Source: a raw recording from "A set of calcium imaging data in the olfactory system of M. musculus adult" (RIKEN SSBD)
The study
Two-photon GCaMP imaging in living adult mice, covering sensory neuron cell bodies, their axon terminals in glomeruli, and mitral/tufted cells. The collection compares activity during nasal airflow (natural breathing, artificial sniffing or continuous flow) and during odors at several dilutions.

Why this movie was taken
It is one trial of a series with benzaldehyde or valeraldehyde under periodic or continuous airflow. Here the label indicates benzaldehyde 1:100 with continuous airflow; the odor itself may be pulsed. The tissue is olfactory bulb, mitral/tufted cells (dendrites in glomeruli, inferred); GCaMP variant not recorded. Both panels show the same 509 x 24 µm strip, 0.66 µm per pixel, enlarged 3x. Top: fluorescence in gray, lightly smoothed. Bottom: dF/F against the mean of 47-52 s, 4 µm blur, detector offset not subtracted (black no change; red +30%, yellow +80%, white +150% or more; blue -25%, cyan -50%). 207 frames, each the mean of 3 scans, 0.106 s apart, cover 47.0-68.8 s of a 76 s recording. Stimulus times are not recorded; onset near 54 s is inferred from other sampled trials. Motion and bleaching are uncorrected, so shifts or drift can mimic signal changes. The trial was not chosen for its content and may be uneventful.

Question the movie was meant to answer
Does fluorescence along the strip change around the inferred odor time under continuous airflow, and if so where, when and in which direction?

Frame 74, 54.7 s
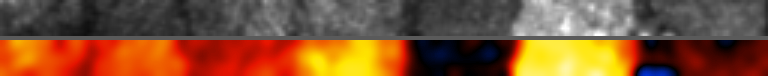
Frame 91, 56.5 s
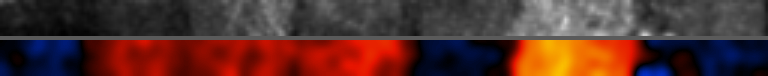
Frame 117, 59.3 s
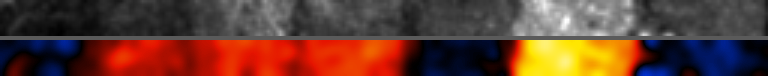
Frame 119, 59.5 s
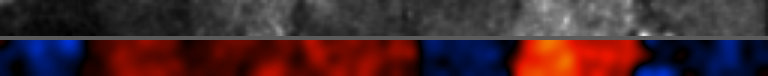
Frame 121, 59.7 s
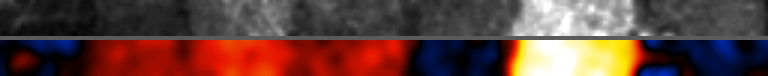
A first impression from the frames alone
One giant first burst at mid-strip, then small bursts about 0.2 s late. Mid-strip exceeds +150% at 54.8-55.2 s, then drops to about +35-40% peaks that come 0.1-0.3 s after the strong responder, which itself hardly adapts over ten bursts. Both receive the same 0.6 s beat, so the difference arises in receptor neurons, their terminals or bulb circuits. An onset detector followed by phase-shifted output would mark both a new odor and its ongoing pulses. That functional reading is inference. Saturated or long-lasting input in high-affinity sensory neurons is one candidate; feedback or feedforward inhibition is another.

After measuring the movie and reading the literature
Giant first burst, later ones small and delayed
In two of two benzaldehyde trials, one spot in a mouse's smell center answered the first odor puff about five times more strongly than later puffs and peaked over a tenth of a second after a neighbor, while in four of four valeraldehyde trials the same spot answered every puff strongly.

Tests this finding most needs could not be run: receptor input, odor arrival and the raw scan rate are missing, and only one pulse period and one dilution are available. Cause and function therefore stay open.

What is seen is firm. Along a strip of mouse olfactory bulb, a glomerulus-like territory at mid-strip brightened by 0.516 at the first pulse of an odor labelled benzaldehyde, then by about 0.10 from the fourth pulse on, while a strong responder nearby stayed within 0.47-0.57. The first/late ratio is about five in 2 of 2 benzaldehyde trials and about one in the responder. In all 18 measured cycles, nine per trial, mid-strip peaks came after the responder's, on average by 0.165 and 0.193 s. The method recovered known delays to within about 0.01 s.

The same territory behaves otherwise with valeraldehyde. In 4 of 4 trials it fires ten large bursts, with ratios of 0.98 and 1.00 in continuous airflow and 1.20 in both periodic ones. The territory and its indicator can therefore follow this rhythm at this brightness, so saturation, bleaching and an inherent slowness do not explain the shrinkage. The odor dependence is the best supported conclusion, for one territory, probably in one animal.

Several measurements limit the reader's story. The first burst is already late, by about 0.06 s at half-rise and 0.12 s at its peak. Shrinkage is not special to this place: three other territories decline, and the one that declines most lags only 0.023 s. Shrinkage and lag may thus have separate causes. In one trial the lag shortens over the train. A nearly silent territory carries a weak beat in the same late phase, although subtracting it leaves the lag unchanged. Smoothing the responder's waveform gives at most 0.09 s of lag, yet that assumes the two receive input at the same moment. Only one of two trials clearly exceeds the quarter-cycle limit of a simple filter.

The cause is untested. Published glutamate imaging shows odor- and concentration-specific adaptation already in the input, with circuit contributions to adaptation and wide latency differences among sensory terminals. Adapting, later input or inhibition trimming each later response could produce this.

Averaging three scans affects all territories alike and cannot create the lag. Display scaling changes absolute percentages, but not the fivefold ratio.

The nearest opened paper, PMC8059884, establishes the kind of effect. This adds a clean odor contrast within one territory under continuous airflow. The source paper was not found, and may plot it.

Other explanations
1. Adapting sensory input. For: glutamate input adapts or not by odor and concentration. Weak or adapted input could also start later. Against: A0 and A adapt with short lags; in 42 the lag shortens while C stays small. 0.55 for the shrinkage.
2. Late receptor input for this odor-receptor pair. For: published onset latencies of sensory terminals span about 280 ms (10th-90th percentile); C's first peak is already late. Against: first half-rise is only 0.06 s late. 0.45 for the lag.
3. Inhibition truncating later responses. For: blocking glutamate receptors reduces adaptation of input; fast interneurons proposed to delay mitral/tufted cells; C and silent D share phase. Against: no inhibition measured. 0.35 for shrinkage.
4. Mixed sister cells, early ones adapting. For: reported diversity. Against: near-uniform phase across columns, though at territory scale it cannot exclude intermixed dendrites. 0.2, overlapping with 3.
5. Shared neuropil or out-of-focus background. For: D has C's phase. Against: C is 2.5-3.3 times larger, borders are sharp, subtraction of D leaves the lag. 0.1 for the lag.
6. Indicator saturation or kinetics. Against: valeraldehyde trials and filter test. Below 0.05 for shrinkage, 0.05 for lag.
7. Motion, focus, bleaching, valve pressure. Against: E is steady; airflow-driven F is hardly modulated during the odor in continuous flow, though it gives a brief transient at odor switching. Baselines do drift in other territories, and the field is displaced by up to about 20 enlarged columns between movies. Below 0.03.

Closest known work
Nearest, PMC8059884 (Moran et al. 2021), opened at passages: glutamate input to mitral/tufted tufts adapts, facilitates or is suppressed over inhalations by glomerulus, odor and concentration; timing also differs by odor in one glomerulus; output calcium matches closely. What is left here: output calcium during what look like odor pulses in continuous airflow, one territory with a fivefold drop plus late peaks for one odor and full following for another. This is an instance, not a new principle.
PMC8578712, opened at passages: postsynaptic blockade reduces adaptation of glutamate input, so circuits contribute.
PMC6597857, opened at passages: diverse mitral/tufted latencies, odor-specific timing in the same glomerulus at the sensory level, feedforward inhibition proposed. Inhalations were spaced to minimise adaptation.
PMC5890244, opened at passages: strongest ligand gives a stereotyped early transient; spikes, first sniff only.
PMC6397952, opened at passages: concentration-change responses; spikes.
Seen in search only: PMC4672005, PMC4585128, PMC8127944. PMC6666444 (peripheral adaptation at high concentration, cited within) could not be opened.

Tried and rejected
Rejected as causes: detector-offset inflation (raw increments), clipping, repeated frames, shared background (D subtracted), failure of the lag method (known shifts recovered), exponential indicator smoothing of E's waveform, inherent inability to follow pulses (valeraldehyde).
Averaging and excerpting: three-scan averaging is the same for all territories in a frame, so it cannot shift C against E by 0.16-0.19 s; it slightly blunts peaks. Light smoothing and the 24 um strip could blend cells. The quadratic fit ignores cycles 1-2. Display gamma, black level and the color scale alter absolute dF/F (my values exceed the panel's), but not the first/late ratio within C beyond any clipping of its brightest pixels.
Withdrawn from my first draft: that the lag exceeds a first-order ceiling in both trials; that valeraldehyde shows no decrement under either airflow (1.2-fold when periodic); that adaptation of input could not produce the lag.
Not runnable: raw-rate cross-correlation, fixed lag against fixed phase, dose, input imaging, periodic benzaldehyde.

